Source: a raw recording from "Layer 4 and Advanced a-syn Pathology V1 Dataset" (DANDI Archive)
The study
Alpha-synuclein preformed fibrils (PFFs), which seed Lewy-like aggregates, were injected into mouse primary visual cortex (V1), and neuronal calcium was imaged there in vivo: layer 4 at 3-6 months after injection, and other mice at an advanced stage.

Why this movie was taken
It is one of many runs collected to follow V1 activity after injection, not chosen for its content; it may be uneventful. Live Scnn1a-Cre:GCaMP8s mouse 1270, 3 months after injection, spontaneous run (no visual stimulus described). The file does not say whether this mouse got fibrils or was a control, or whether it was awake. Two-photon imaging; GCaMP8s, mainly in layer 4 excitatory neurons, brightens when they fire and does not label aggregates. Left: fluorescence, fixed contrast. Right: same field, dF/F against each pixel's 30th percentile in this clip, 0% (black) to +151% (white); fine speckle is noise, embossed edges are tissue motion. Raw frames 1526-2125 of 3000 (10 Hz), 4 averaged per frame (0.4 s), 150 frames, 0-59.6 s of clip time; brief events are blurred. Frames rigidly aligned (up to 3 px) and smoothed; bleaching not corrected. Spatial scale not recorded; orientation may be rotated or mirrored.

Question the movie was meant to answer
What spontaneous calcium activity, if any, do the labelled V1 neurons show during this minute, in which cells, when, and how is it related between cells?

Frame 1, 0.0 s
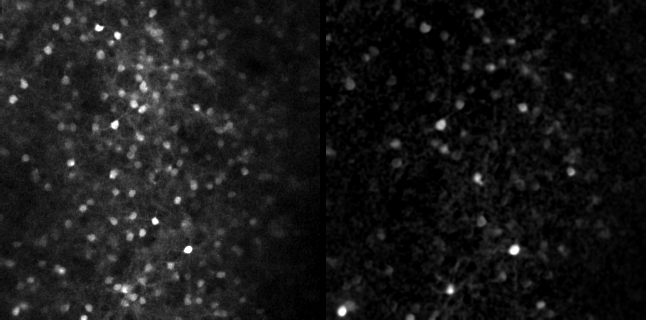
These are excitatory neurons of mouse V1, mainly in layer 4, where thalamic axons deliver visual input and neighbouring layer 4 cells amplify it through recurrent synapses. When such a neuron spikes, voltage-gated channels admit calcium, GCaMP8s binds it and brightens, and the signal then decays as calcium is pumped out and buffered. With no stimulus described, firing here would reflect ongoing thalamic and cortical drive and behavioural state. The run asks which cells fire, and whether they fire together. Misfolded synuclein could alter that, but the reporter does not show aggregates and this mouse's treatment is unknown.

The network is already active as the clip opens, but sparsely. Well over a hundred somata are visible, and only a handful stand strongly above their own baselines, most clearly one in the lower centre and two near the lower margin. A larger scattered set is modestly raised, probably from weaker firing or calcium still decaying from earlier spikes. One active neuron also shows a thin raised neurite, so its calcium signal probably extends into a dendrite. Active cells lie among quiet ones rather than in one patch. Resting brightness is a poor guide to firing: some of the brightest somata show little change, probably reflecting high expression or high resting calcium.

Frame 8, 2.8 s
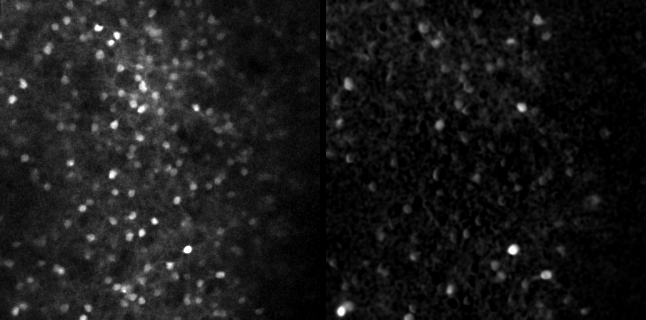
Activity passes from some neurons to others while a diffuse signal rises briefly across the tissue, with no sign of a population-wide somatic burst. At 0.4-1.2 s the tissue between somata gains about 10% in every part of the labelled field, then drops back by 1.6 s. This may be shared neuropil activity, but movement edges at 0.8 s leave a focal contribution possible.

Just right of the strongly active lower-centre neuron, a soma that was near baseline begins to brighten by about 2.0 s and is clearly raised at 2.4-2.8 s, with a thin process briefly raised beside it; it has probably fired a short run of spikes. A cell near the left margin also gains signal from about 2.0 s. Meanwhile the mid-field neuron and one of the two lower-margin cells fade over the interval, as expected when firing slows and calcium is cleared.

The lower-centre neuron and the other lower-margin cell stay strongly raised throughout. GCaMP8s usually decays within about a second after brief firing, so these two are probably still spiking, although slow clearance after a heavy calcium load, hidden by display saturation, could contribute. Two near-simultaneous rises are too few to show coupling, and the crescent-shaped edges on many somata at 0.8 and 2.8 s reflect tissue movement, not shared firing.

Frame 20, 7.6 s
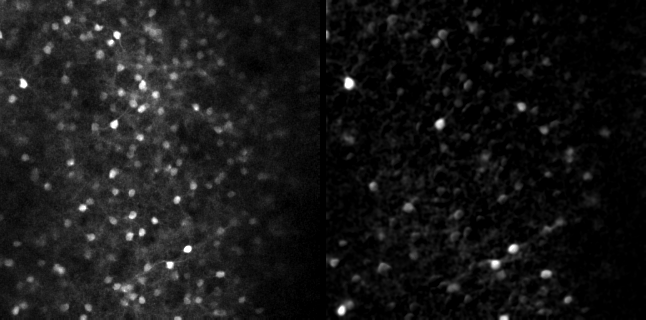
Activity is handed on again as three well-separated neurons strengthen, still without a population-wide burst. The soma near the left margin dips at 3.6 s, then climbs in steps to a strong signal by 7.6 s. A mid-field soma follows a similar course, rising mainly from 6.0 to 6.8 s. These ramps suggest repeated spiking that outpaces calcium clearance. The third neuron, beside the lower-centre cell, gives a moderate transient at 4.4-5.2 s, eases, then brightens sharply by 7.6 s, probably with a stronger burst.

A long, thin process lights up with that last neuron, running away from it on both sides and past the lower-centre soma. It is probably dendritic calcium from back-propagating spikes, but its owner is uncertain, and a slight focal shift may have helped expose it. Contact between the two cells cannot be inferred. The lower-centre neuron itself eases somewhat, while the lower-left corner cell stays high. The partly overlapping ramps may reflect shared drive, but one episode cannot separate that from coincidence.

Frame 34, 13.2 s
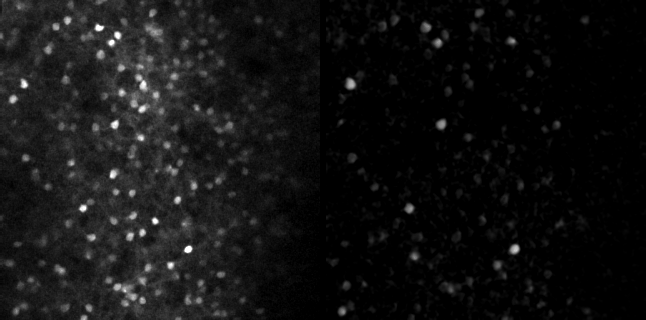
The burst beside the lower-centre neuron dies away while other cells keep firing, so activity turns over cell by cell without a population burst. The burst neuron is still strong at 8.4 s, clearly weaker at 9.6 s and only modestly raised from 10.4 s, consistent with a short spike run followed by calcium clearance. Its long process fades sooner, weakening from 8.0 s and mostly gone by 8.8-9.2 s, as expected if thin dendrites clear calcium quickly, though a focal change could contribute.

The lower-centre and left-margin neurons stay high almost throughout, which favours repeated spiking over slow clearance from one event. The mid-field neuron weakens, then rises again at 11.2 s, probably with a new run of spikes. The lower-left corner cell also rebounds then, but a diffuse field-wide rise at that moment could reflect neuropil activity or tissue movement, so their coupling remains unproven.

By 12.4-13.2 s several somata near the upper margin rise together. They may share input, but a small focal shift could also contribute.

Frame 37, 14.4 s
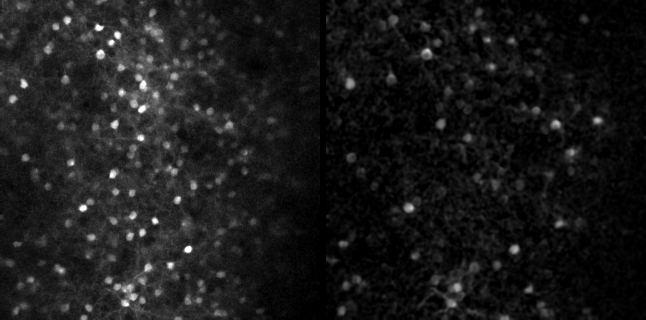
The network makes its most coordinated step so far: about a dozen scattered somata brighten together at 14.0-14.4 s, more than independently timed cells would be expected to do, while a diffuse rise of about 7% spreads through the tissue between them. Several somata right of centre begin rising by 14.0 s. Others stand out mainly at 14.4 s, including one near the upper left, one in the upper centre and a pair in the lower-margin cluster, where branching processes also light up, probably dendrites carrying spike-evoked calcium.

The neuropil mixes dendrites and axons, including those of cells outside the plane, so its rise probably reflects shared thalamic, recurrent or arousal-related drive. The diffuse part is no larger than the rises near 1 s and 11 s; what sets this moment apart is the joint recruitment of cell bodies. Recruitment is still selective, since most somata stay dim. The left-margin and mid-field neurons ease slightly, and the upper-margin group partly fades.

The tissue is steadier here than in most of the clip and the newly active somata are filled bodies, which favours shared activity, though a small focal shift cannot be excluded. Whether the signal decays like calcium or stays as a step should help separate the two.

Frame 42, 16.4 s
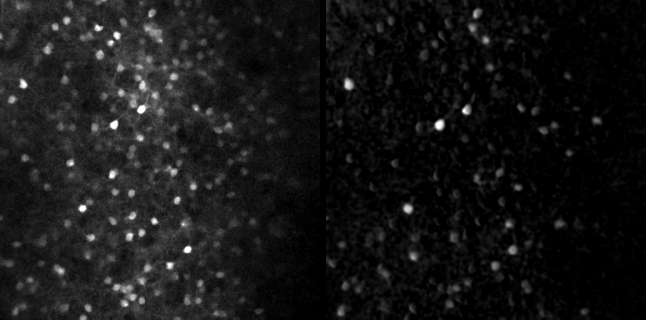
The jointly recruited cells wind down, and firing concentrates again in a few neurons. The lower-margin pair and its processes fade gradually after 14.8 s, and the upper-left soma and several right-of-centre somata weaken too. This decay, rather than a lasting step, favours calcium transients for these cells. The diffuse signal halves by 14.8 s, then returns across the whole field at 15.6-16.0 s, at least as strongly as before and most in the upper field, where it reaches about 11%. Few embossed edges accompany this second rise, so a brief bout of neuropil activity is the likelier reading, although tissue movement is not excluded.

The mid-field neuron fires a new, stronger run: it rises at 15.2 s and is near display saturation by 15.6 s, when processes on opposite sides light up, probably its dendrites carrying back-propagating spikes. They dim by 16.4 s while the soma stays bright. A neighbour up and to the right starts faintly at 15.6 s and is strong by 16.4 s. That lag is much longer than a synaptic delay, so it suggests overlapping drive or coincidence more than a direct relay. The left-margin neuron also strengthens again from 15.2 s.

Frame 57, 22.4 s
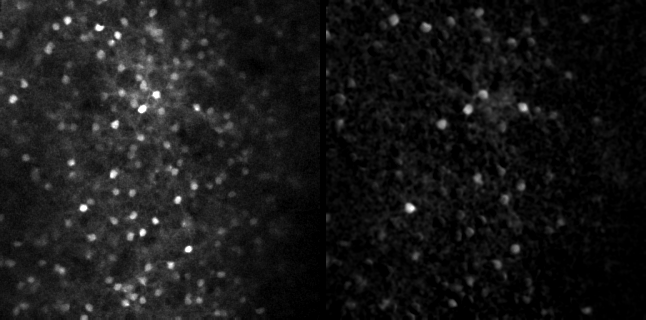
Activity stays sparse and keeps changing hands. The left-margin neuron ends its long active spell, fading from 18.4 s to near baseline by 22.4 s, probably because spiking slows and calcium is cleared. The mid-field neuron also weakens after 17.6 s but remains raised for several seconds, longer than GCaMP8s usually takes to decay, so it probably keeps firing at a lower rate. Its up-right neighbour dips at about 17.2 s, then rebounds by 18.0-18.4 s as the mid-field cell declines; their divergent courses argue against tight coupling. A soma in the lower field, left of centre, stays strong throughout.

Two somata near the upper-left margin join by 21.6-22.0 s. By 22.4 s, another neuron just above the mid-field pair and one to its right brighten, with a diffuse patch between them. Similar haze appears elsewhere from 17.6 to 19.2 s, perhaps from local bouts of neuropil activity. The widespread embossed edges at 20.4 s instead indicate tissue movement.

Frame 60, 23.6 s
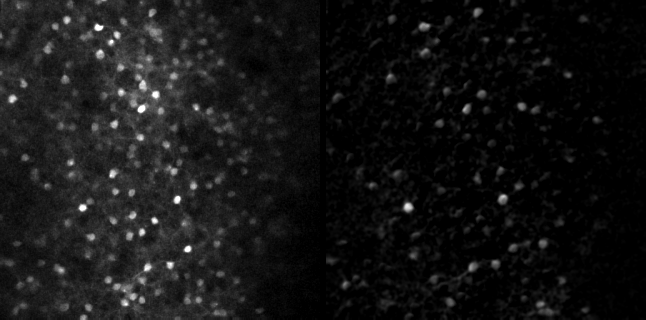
Activity shifts toward the lower field, though tissue movement may account for part of the change. The diffuse patch between the two recently recruited neurons is mostly gone by 22.8 s, consistent with a brief local bout of neuropil activity. The mid-field neuron fades steadily and the recruited neuron on the right eases, probably as firing slows. The up-right neighbour peaks at 22.8 s before dimming. The strong neuron left of centre in the lower field persists, probably still spiking.

By 23.2 s a lower-centre soma brightens together with a long, thin process running toward the lower-margin cluster, and both remain at 23.6 s; probably calcium has entered its dendrite during spiking. A soma right of centre climbs more gradually, suggesting repeated spikes. A few upper-left somata also join.

Embossed edges at 22.8 s precede these joint gains, so a small focal shift could have exposed the process and some cells. Later decay would favour firing; a lasting step would favour movement.

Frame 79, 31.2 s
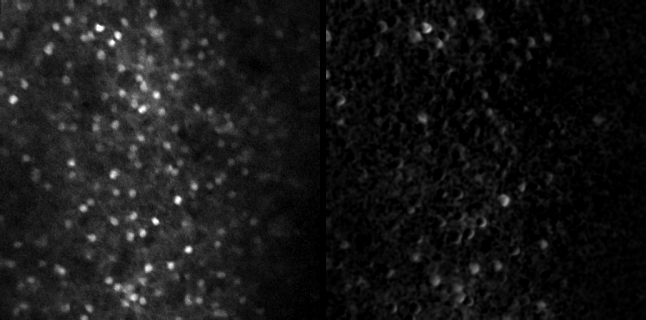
Firing passes to a neighbour in the lower field, then strong activity thins out. The lower-centre soma weakens by 24.8 s and its long process largely disappears, favouring a calcium transient over the lasting focal step left open earlier. The soma just to its right, the same neuron that burst at 7.6 s, rises sharply at 24.4 s. Its two-sided process lights up again along the path seen then and is back near background by 25.6 s, with the soma still at about 70% of its peak. Seeing soma and process rise together twice makes it more likely that this cell owns the process, and the earlier loss in the thin branch fits faster dendritic clearance, with perhaps continued low-rate somatic firing.

The long-active neuron left of centre in the lower field declines stepwise and is close to baseline by 30.0 s, so its sustained spiking has probably stopped. The mid-field neuron gives one more modest rise at 24.4-24.8 s, then fades, as does its up-right neighbour. The neuron just above that pair, recruited at 22.4 s, instead strengthens to about 26.8 s before declining, another sign of loose coupling. A right-of-centre soma and one near the upper-left margin remain active through 30.0 s. At 31.2 s, widespread embossed edges indicate tissue movement, not a population burst.

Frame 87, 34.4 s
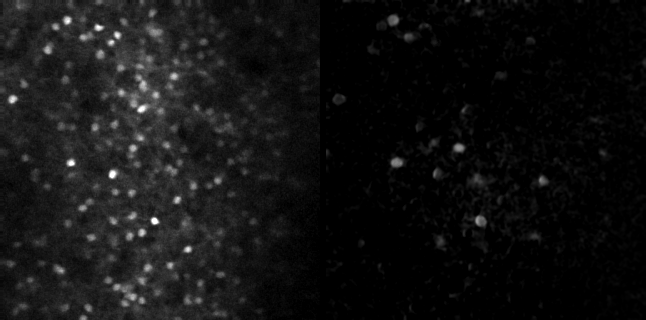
Tissue movement from 31 to 33 s leaves a partly different set of cells in focus, and activity settles among them. Many weakly raised somata lose signal together between about 31.6 and 33.6 s, with no separate decays, while other resting somata gain. Such two-way change across inactive as well as active cells fits an axial shift better than a network-wide fall in firing. The long-active right-of-centre neuron fades in the same window, so its loss cannot safely be read as the end of its spiking.

One soma left of mid-field still gives a clear brief event: it rises at 31.6 s, peaks at 32.0-32.4 s and is faint by 34.4 s, as expected from a short spike burst followed by calcium clearance. A soma just below it brightens by 32.8-33.6 s and then eases. The near-centre soma to its upper right climbs from 32.4 s and is strong by 33.6 s, as is an upper-left neuron from 33.2 s; both may be firing, but refocusing could have exposed them. By 34.0 s a cell farther left and one in the lower centre are also clearly active, and another right of centre strengthens by 34.4 s. These staggered onsets suggest loosely shared drive at most.

Embossed edges largely vanish by 34.4 s, when the active somata stand out as filled bodies; this argues against sideways displacement but not against a change of depth. A diffuse patch among them at 34.0-34.4 s may be local neuropil or an out-of-focus cell.

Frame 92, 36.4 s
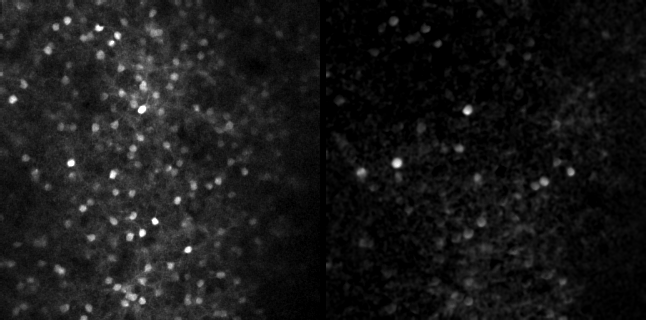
Firing regroups around a few strong neurons while a weaker, shared signal spreads through the tissue. The soma farther left, already active, jumps to near display saturation at 35.2 s and stays there. The mid-field neuron's up-right neighbour, active earlier and then quiet, climbs again from 34.8 s and is strong by 35.2 s; both cells are probably spiking repeatedly. The near-centre neuron stays moderately raised. The lower-centre neuron eases only slightly and is joined at 35.2 s by a soma just below and to its left, while the upper-left one fades more clearly.

On the right, one soma brightens from 35.2 s and another, beside the already active right-of-centre neuron, by 35.6 s. A cell near the left margin joins by 36.0 s. Meanwhile diffuse signal builds from 35.2 s and reaches much of the lower and right field by 36.4 s. This could be neuropil activity from shared input or arousal, but most somata stay dim.

Tissue movement at 34.8-35.2 s precedes these gains, and the earlier diffuse patch sharpens into a cell-like body. That favours an out-of-focus cell over local neuropil, and hints that a small focal shift contributes. Movement is slight by 36.4 s, so the diffuse rise itself may well be neuronal.

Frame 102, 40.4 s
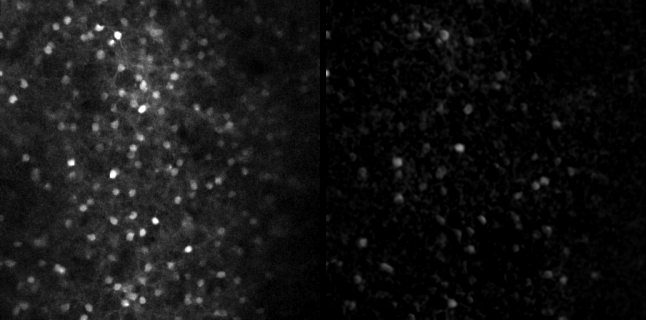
The shared signal peaks at about 36.8 s, then clears, and firing passes to other scattered neurons, again without a population burst. The diffuse rise reaches about 10% in the middle and lower field while the tissue is steady, then is broken up by tissue-movement edges at 37.2 s and mostly gone by 37.6-38.4 s. This fits a brief neuropil bout, but the later movement means a focal contribution to its loss cannot be excluded.

The two dominant neurons decline separately: the one farther left drops from near saturation by 37.6 s but stays raised, while the up-right neighbour above mid-field fades unevenly toward baseline by 40.4 s. Both probably slow their spiking. The near-centre soma between and below them, moderately raised since about 33.6 s, strengthens a little from 38.4 s and persists, probably with continued spiking. A lower-left soma brightens from 36.8 s, peaks around 38.0 s and holds most of that signal until 40.0 s, suggesting a spike run of a few seconds.

Near the upper margin, one neuron brightens from about 39.2 s, and by 40.4 s a thin process below it stands out, probably a dendrite carrying spike-evoked calcium. Weak haze around it at 39.6-40.4 s could be neuropil, although movement at 39.2 s may have helped expose the process.

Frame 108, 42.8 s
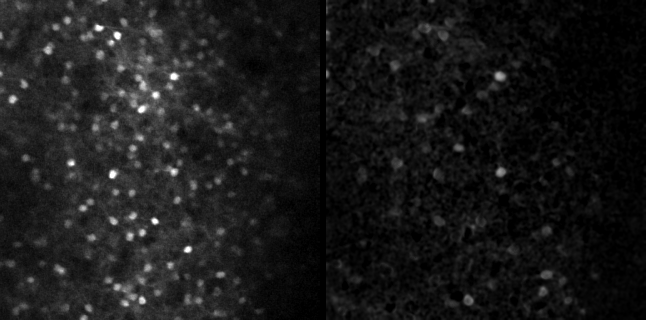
Firing passes to two well-separated neurons on the right of the labelled band, while the previously active set winds down. The lower one climbs from about 41.2 s and is clear by 42.4 s, with a faint thin process beside it, possibly a dendrite. The upper one appears at 42.4 s and is strongest at 42.8 s. Both have probably begun spike runs, and their staggered onsets point to loosely shared drive or coincidence rather than a synchronous burst. A lower-margin neuron is also strong from about 40.8 to 41.6 s.

The mid-field neuron's up-right neighbour, lying between the two right-hand cells in height, recovers to a moderate signal by 42.0 s, then fades. The near-centre neuron below it and the cell farther left decline gradually, consistent with less spiking and calcium clearance. A soma beside them rises slowly to about 42.0 s, then eases. The upper-margin neuron outlasts its process and dims by 42.8 s.

Haze of nearly 10% spreads by 42.8 s, possibly neuropil activity. Movement edges at 41.6 and 42.4 s, and newly dark somata, suggest that a focal shift contributes, including to the lower-margin gains.

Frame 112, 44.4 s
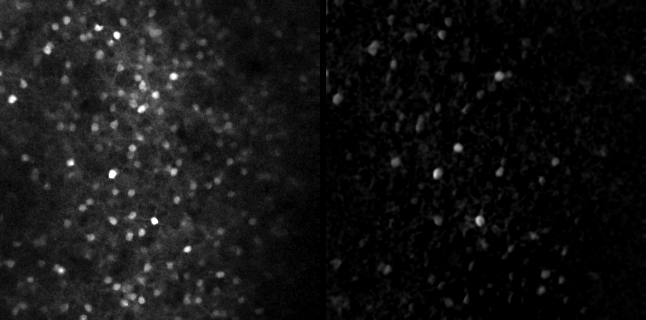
Firing shifts back toward the middle and lower centre as the weak, shared signal clears. The near-centre neuron dips until 43.6 s, then rebounds by 44.0-44.4 s. The soma below and to its left begins strengthening earlier, from 43.2 s, and stays strong, while a lower-centre neuron rises sharply between 43.6 and 44.4 s. These staggered gains probably reflect renewed spiking with at most loosely shared drive.

Of the two recently recruited right-hand neurons, the lower fades steadily, consistent with calcium clearance after reduced firing, but the upper stays raised and probably keeps firing. An upper-left soma brightens from 43.2 s and is strongest around 44.0 s; a lower-left one is raised at 43.6-44.0 s, then dims.

The haze and lower-margin gains largely fade, so neither was a lasting focal step. However, movement edges from 43.6 to 44.4 s make small changes uncertain, including a left-margin soma that stands out only at 44.4 s.

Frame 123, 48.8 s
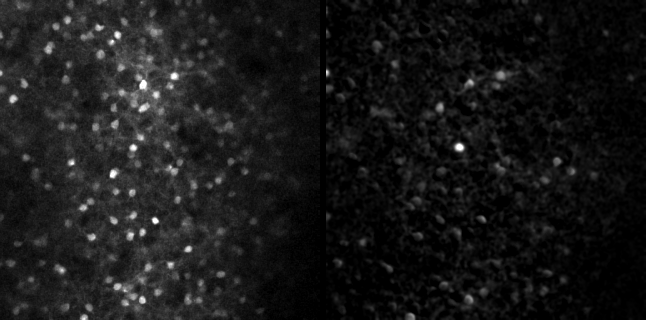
Firing narrows to one dominant neuron, then a diffuse signal returns with a scattered group of new cells. The near-centre neuron stays raised throughout and steps up to display saturation by 48.0 s, when a thin process above it lights up briefly. It has probably intensified its spiking, with calcium also entering a dendrite. Its neighbours below and to the left, and the lower-centre neuron, fade over several seconds as their firing slows, so the cells that rose together at 44 s do not stay coupled. A soma above and left of it holds a modest signal from 46.0 s.

The left-margin soma remains a filled body at 45.2 s before fading, which favours real calcium over movement.

At 48.8 s two upper-field somata brighten along a thin raised process, and several other somata, including a few right of centre, rise in the same moment amid 7-8% haze. The number rising together is comparable with the coordinated step at 14.0-14.4 s. Shared input to cells and neuropil could do this, but embossed edges leave a focal shift possible; decay over the next seconds would favour activity.

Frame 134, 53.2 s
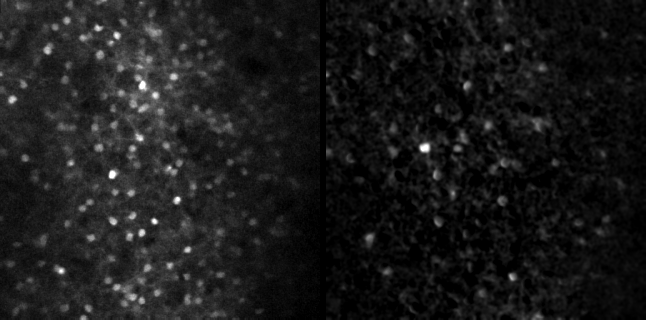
The dominant near-centre neuron winds down, and a neighbour to its left takes over. The near-centre cell holds strong through 51.6 s, then drops by 52.4 s and is only modestly raised by 53.2 s, probably because its long spike run has ended and calcium is being cleared. The neighbour, near baseline at 51.6 s, is moderately raised at 52.4 s and at display saturation by 53.2 s. This may be a fresh burst, but the handover need not mean a synaptic link.

The upper-field process is largely gone by 50.4 s, and its two somata, one of which first strengthens to about 50 s, fade unevenly afterwards, as do the right-of-centre cells. That favours the activity reading left open at 48.8 s. A lower-centre soma is raised from 50.4 to 51.6 s, and a neuron up and to its right stays raised from 51.6 s.

From 52.0 s haze returns and several further somata rise together over about a second, most only weakly, while others dim. By 53.2 s a previously faint spot with thin processes stands out above the near-centre cell. Movement grows strong by then, so a focal shift probably contributes to these late changes, possibly including the neighbour's jump.

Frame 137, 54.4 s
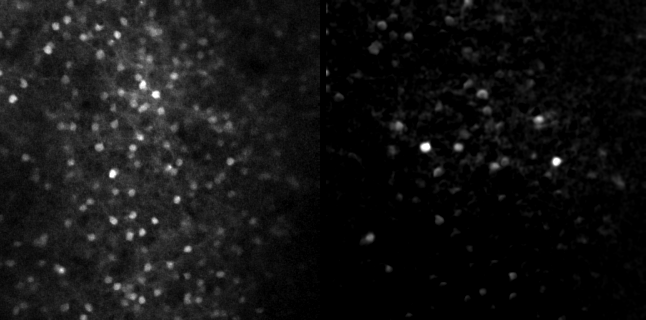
Firing settles into a few strong cells as the shared haze clears. The neuron left of the near-centre cell stays at display saturation throughout, even as the surrounding signal falls, so sustained spiking now looks more likely than a focal jump. Well to its right, another soma is only faint until 53.6 s, clearly raised at 54.0 s and saturated by 54.4 s, probably from an accelerating spike burst. The two start more than a second apart, so they do not show a synchronous event.

Between them, a small soma rises to about 54.0 s and then eases. Farther up, a ragged patch strengthens at 53.6 s and resolves into a soma by 54.0 s, so refocusing may contribute to its gain. The near-centre cell partly rebounds by 54.4 s, when an upper-centre neuron and several upper-left somata also stand out.

The lower field darkens abruptly at 54.4 s, falling about 14% below its usual level, and inactive somata there lose a similar share of their resting fluorescence while the upper field does not follow. Loss of neuropil activity alone would not dim silent cell bodies so evenly, so a local change of focus or light collection is the likelier cause.

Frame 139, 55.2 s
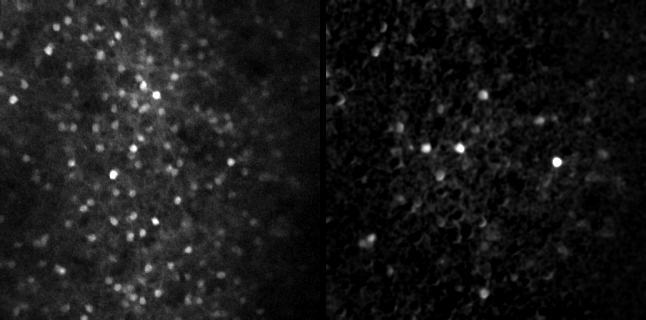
Firing swings back to the near-centre neuron, whose rebound continues: it strengthens at 54.8 s and reaches near display saturation by 55.2 s, probably with a new spike run. The neighbour to its left eases slightly but stays strong, so their earlier handover was not a lasting switch; the two cells can be active together, with different time courses. The strong soma well to the right stays saturated, which favours continued spiking over one brief burst.

Elsewhere, the small soma pair between these cells fades by 55.2 s and the ragged-patch neuron above them dims, probably through calcium clearance, while the upper-centre neuron holds. A lower-margin soma is faint at 54.8 s and clear by 55.2 s.

Weak haze returns near the centre at 54.8 s, then spreads into the lower field. It could be neuropil activity, but embossed edges and darkened somata at 55.2 s point to tissue movement, which may also contribute to the lower-margin gain and the upper-left losses.

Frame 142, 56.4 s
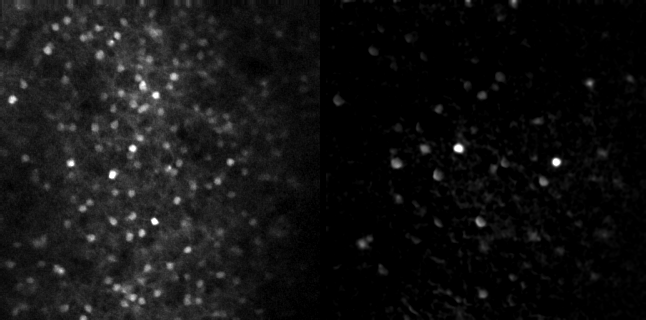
The two strongest neurons keep firing while their neighbours' activity turns over around them. The near-centre neuron and the strong soma well to its right stay at or near display saturation throughout, so both are probably still spiking. The cell left of the near-centre neuron instead falls steadily to a modest signal by 56.0-56.4 s. The upper-centre neuron holds to 55.6 s, then drops quickly to a weak signal by 56.4 s. Both losses are consistent with slower firing and calcium clearance, but they start at different times, so the cells active together at 55.2 s are not locked to a common course.

Diffuse signal peaks across the field at 55.6 s and has nearly gone from the upper field by 56.4 s. This could be a brief neuropil bout, but dark somata and crescent edges at its peak implicate movement too. As it clears, several somata stand out modestly, including one left of centre, one in the lower centre and one just below the strong right-hand cell. The last strengthens steadily from 55.6 s, which favours weak spiking; the first two pass from crescents to filled bodies, so movement may account for part of their gain.

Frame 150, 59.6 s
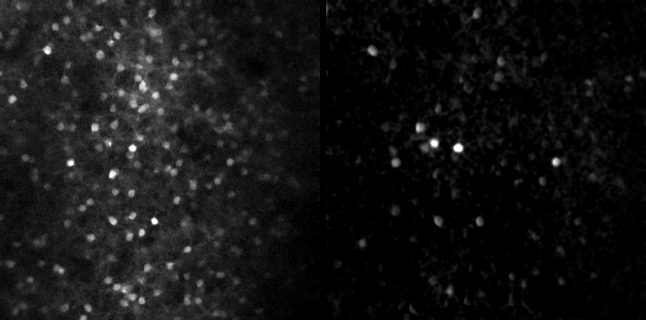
Firing stays concentrated in the near-centre neuron, which remains saturated to the end, while a small group beside it is recruited. A soma up and to its left is faint at 58.0 s and clear by 58.4 s. A smaller one, between the near-centre neuron and its still weakly raised left neighbour, appears at 58.4 s and saturates by 59.2 s. This is the same neuron that gave the brief transient at 31.6-32.4 s, so it has stayed quiet for most of the half minute between. Both cells probably spike, and they persist after the movement edges of 58.0-58.4 s clear, though a small focal shift could have helped expose them. The strong right-hand neuron weakens from 56.8 to 58.8 s, then partly recovers. The lower-centre soma brightens at 57.6 s with a short process, probably a dendrite, then fades by 59.2 s.

Across the minute, these V1 neurons fired sparsely, in brief bursts or multi-second runs with mostly staggered onsets. Somatic firing never became population-wide, although small groups of about a dozen cells sometimes rose together. Loosely shared drive is plausible, but movement, including a lasting focal shift near 31-34 s, limits claims of coupling, and nothing here can be attributed to synuclein.

